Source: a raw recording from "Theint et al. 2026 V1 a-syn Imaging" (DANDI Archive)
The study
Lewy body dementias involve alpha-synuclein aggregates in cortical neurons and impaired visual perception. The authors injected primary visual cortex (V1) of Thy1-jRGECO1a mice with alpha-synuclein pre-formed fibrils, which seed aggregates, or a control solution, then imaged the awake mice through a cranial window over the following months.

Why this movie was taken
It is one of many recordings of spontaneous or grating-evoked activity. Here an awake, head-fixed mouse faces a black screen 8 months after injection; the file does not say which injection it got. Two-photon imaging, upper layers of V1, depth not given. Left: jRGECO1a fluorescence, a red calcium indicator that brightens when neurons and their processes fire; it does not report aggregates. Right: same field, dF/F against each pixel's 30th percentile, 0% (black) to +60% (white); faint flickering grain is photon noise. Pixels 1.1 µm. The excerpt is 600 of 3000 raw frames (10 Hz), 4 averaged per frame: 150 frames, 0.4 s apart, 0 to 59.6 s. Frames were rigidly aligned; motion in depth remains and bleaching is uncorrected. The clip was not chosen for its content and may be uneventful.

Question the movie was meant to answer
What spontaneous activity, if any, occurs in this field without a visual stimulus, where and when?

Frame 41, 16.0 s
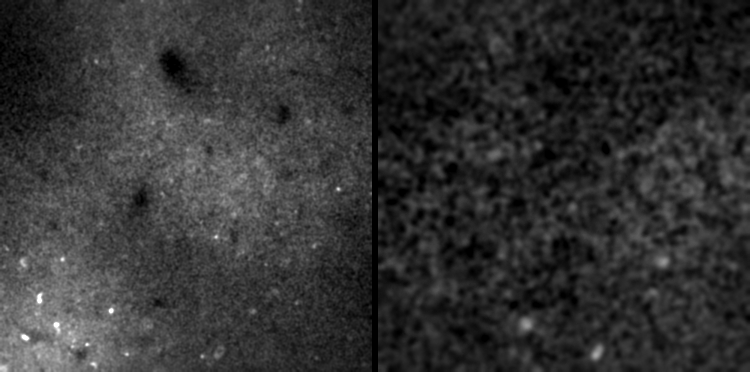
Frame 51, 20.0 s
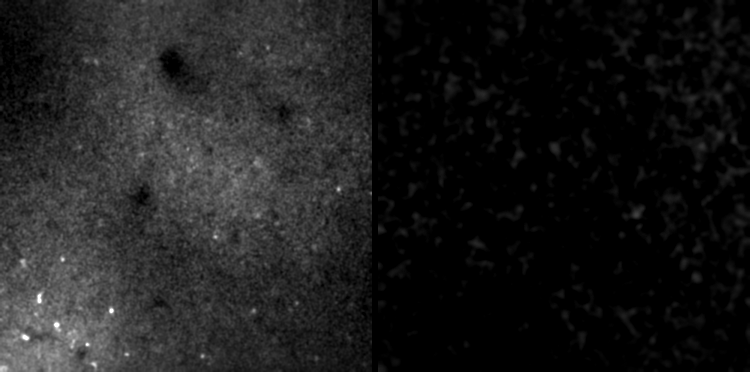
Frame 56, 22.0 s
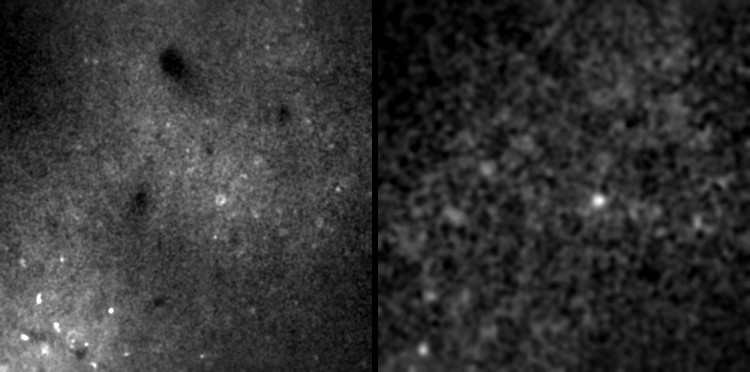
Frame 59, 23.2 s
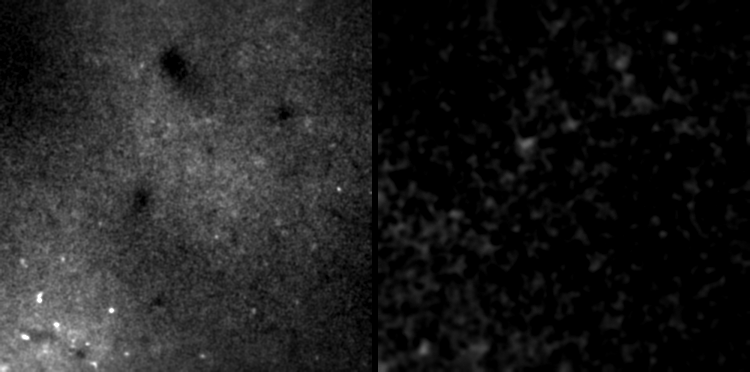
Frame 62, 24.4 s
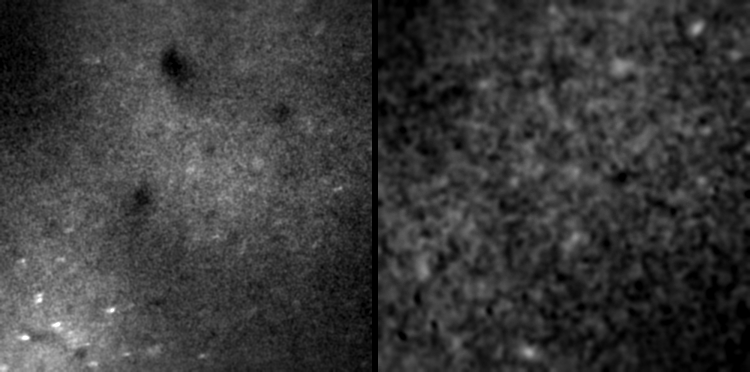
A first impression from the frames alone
The right side often leads the left in both rises and falls of the shared neuropil signal. The notes and frames show the right or centre changing first in rises at 15.6-16.0, 35.2-35.6 and 58.0-59.2 s, and in falls at 22.8, 25.2-25.6 and 54.8 s. The lower left also drains last at 46.0 s. A fixed tilt would give a side-to-side difference but not necessarily the same side leading in both directions; a delayed or travelling population signal would. Inference: activity may sweep across V1, or the lower left may hold slower processes. Counterexamples are rises favouring the left at 8.8 and 41.2-41.6 s and the fall at 20.0 s, which spared the right. Some supporting cases fall while the tissue was displaced.

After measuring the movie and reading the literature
No consistent right-to-left sweep once one episode goes
In one minute of spontaneous activity in a mouse's visual cortex the lower left of the picture lagged the right by under a tenth of a second on average, but about half of that lag comes from a single five-second episode in which the image also changed, and the remainder cannot be told from zero.

Three tests the claim needs could not be run: lag at 10 Hz, a calcium-independent reference, and correction for scan direction. The cause of any lag is therefore untested.

The upper layers of visual cortex carry a fluctuating glow from many axons and dendrites. The first reader saw the right of this field change before the lower left, in rises and falls.

Over the whole clip there is a lag: right to lower left +0.074 s (95% CI 0.020 to 0.129), graded across the field and robust to a stricter mask. It is under a fifth of a movie frame. But the claim that the right often leads is weak when counted: right first in 21 of 43 swings, lower left in 12, ties in 10; in stable frames 17, 9 and 7 of 33. Neither differs clearly from chance.

One episode, 21.6-26.4 s, carries about half the lag. Without it the lag is 0.038 s (CI -0.005 to 0.077), and none of 110 other windows of that length has such an effect; the second episode, 35.6-38.8 s, has none. Lag is 0.017 s before and 0.049 s after the first episode, so a small residual may be real.

A lead in both directions is not shown in stable frames: half-crossing means are near zero for both. Against this, one slope measure gives the right a lead in rises outside the episodes (0.102 +/- 0.047 s), though none in falls.

Why the first episode differs is open. Fine structure changes then even in the right half, which suggests displacement. But the right-half measure follows the left-right difference only weakly within episodes, and explains nothing outside them; my earlier, stronger figure used a score that partly reads brightness. Real activity during movement is equally possible.

Other movies are mixed. Right-to-lower-left lag excludes zero in one of five in each direction. Right-to-left lag is small, positive and excludes zero in both other movies of this mouse, but remains in stable frames only in the gratings movie. A fixed scan skew, or a weak wave, could do that.

Awake V1 neuropil is known to be coherent with gentle spatial decline (PMC5519560), and waves are known in awake cortex (PMC10015011). Nothing new is established, and the preprint could not be read.

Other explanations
1. Displacement artefact making the left component: plausible for the episodes (structure changes), unproven, evidence for and against above; about half of the leading explanation's weight.
2. Real local activity in the lower left, perhaps with movement or arousal: the other half. For: lower-left minus right has sd 2.7% outside the episodes against 0.09% half-split noise, not explained by right-half structure. No behaviour record was available.
3. Travelling wave, about 10%. For: graded whole-clip lag; positive lag after the first episode (0.049 s); rise slope 0.102 +/- 0.047 s; small same-direction right-to-left lags in both other movies of this mouse. Against: CIs include zero without one episode, five of six strips synchronous, no fall lead outside the episodes, opposite sign in mouse 328.
4. Slower decay in the lower left, about 10%. For: 0.4 s autocorrelation 0.57 left, 0.49-0.51 right. Against: stable falls show no consistent delay; the lower left was not fitted separately.
5. Line-scan skew, about 10%: up to 0.1 s along an unknown slow axis; could produce the small residuals; untested.
6. Bleaching, clipping, photon noise as sole causes: unlikely.

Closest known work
Nearest: PMC5519560 (passages opened): awake mouse V1 neuropil patches correlate at about 0.67 and the correlation falls gently over 200 um. Same: a coherent neuropil signal with local departures. Differs: visual stimulation, layer 2/3, other indicators; no lag in the passages read. What is left as new: nothing established.
PMC10015011 (passages opened): voltage waves in awake mouse cortex, large waves 20-40 mm/s, local patterns near 3 mm/s. Same: spontaneous propagation. Differs: mesoscopic voltage imaging; over about 0.27 mm this is 7-14 or 90 ms (my arithmetic), under one movie frame.
PMC7318612 (passages opened): axial shifts of several microns change fluorescence in awake mouse V1. Same: the possible confound. Differs: boutons, with a reference channel.
PMC5401891 (not opened; abstract): slow waves occur under sedation and in resting wakefulness.

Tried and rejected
Withdrawn from my first report: that two episodes carry the lag (only the first does); that an R2 of 0.735 shows displacement (the score is partly a brightness measure); that 0 of 5 movies repeat it (the result is mixed); and the label 'artefact' (cause untested).
Rejected: locally active spots as the source (strict mask leaves 0.080 s); photon noise (0.09%). Regression on the structural score did not remove the lag (0.071 s). Punctum brightness as depth marker: mixed changes, -0.55 to +0.34, not decisive. Stationary-null p = 0.0003 not relied on, since one episode dominates. Four-frame averaging and rigid alignment act on both sides alike and should not create a lag (inference), but averaging limits resolution, scan skew may add up to 0.1 s, and a 60 s excerpt lets one episode dominate.

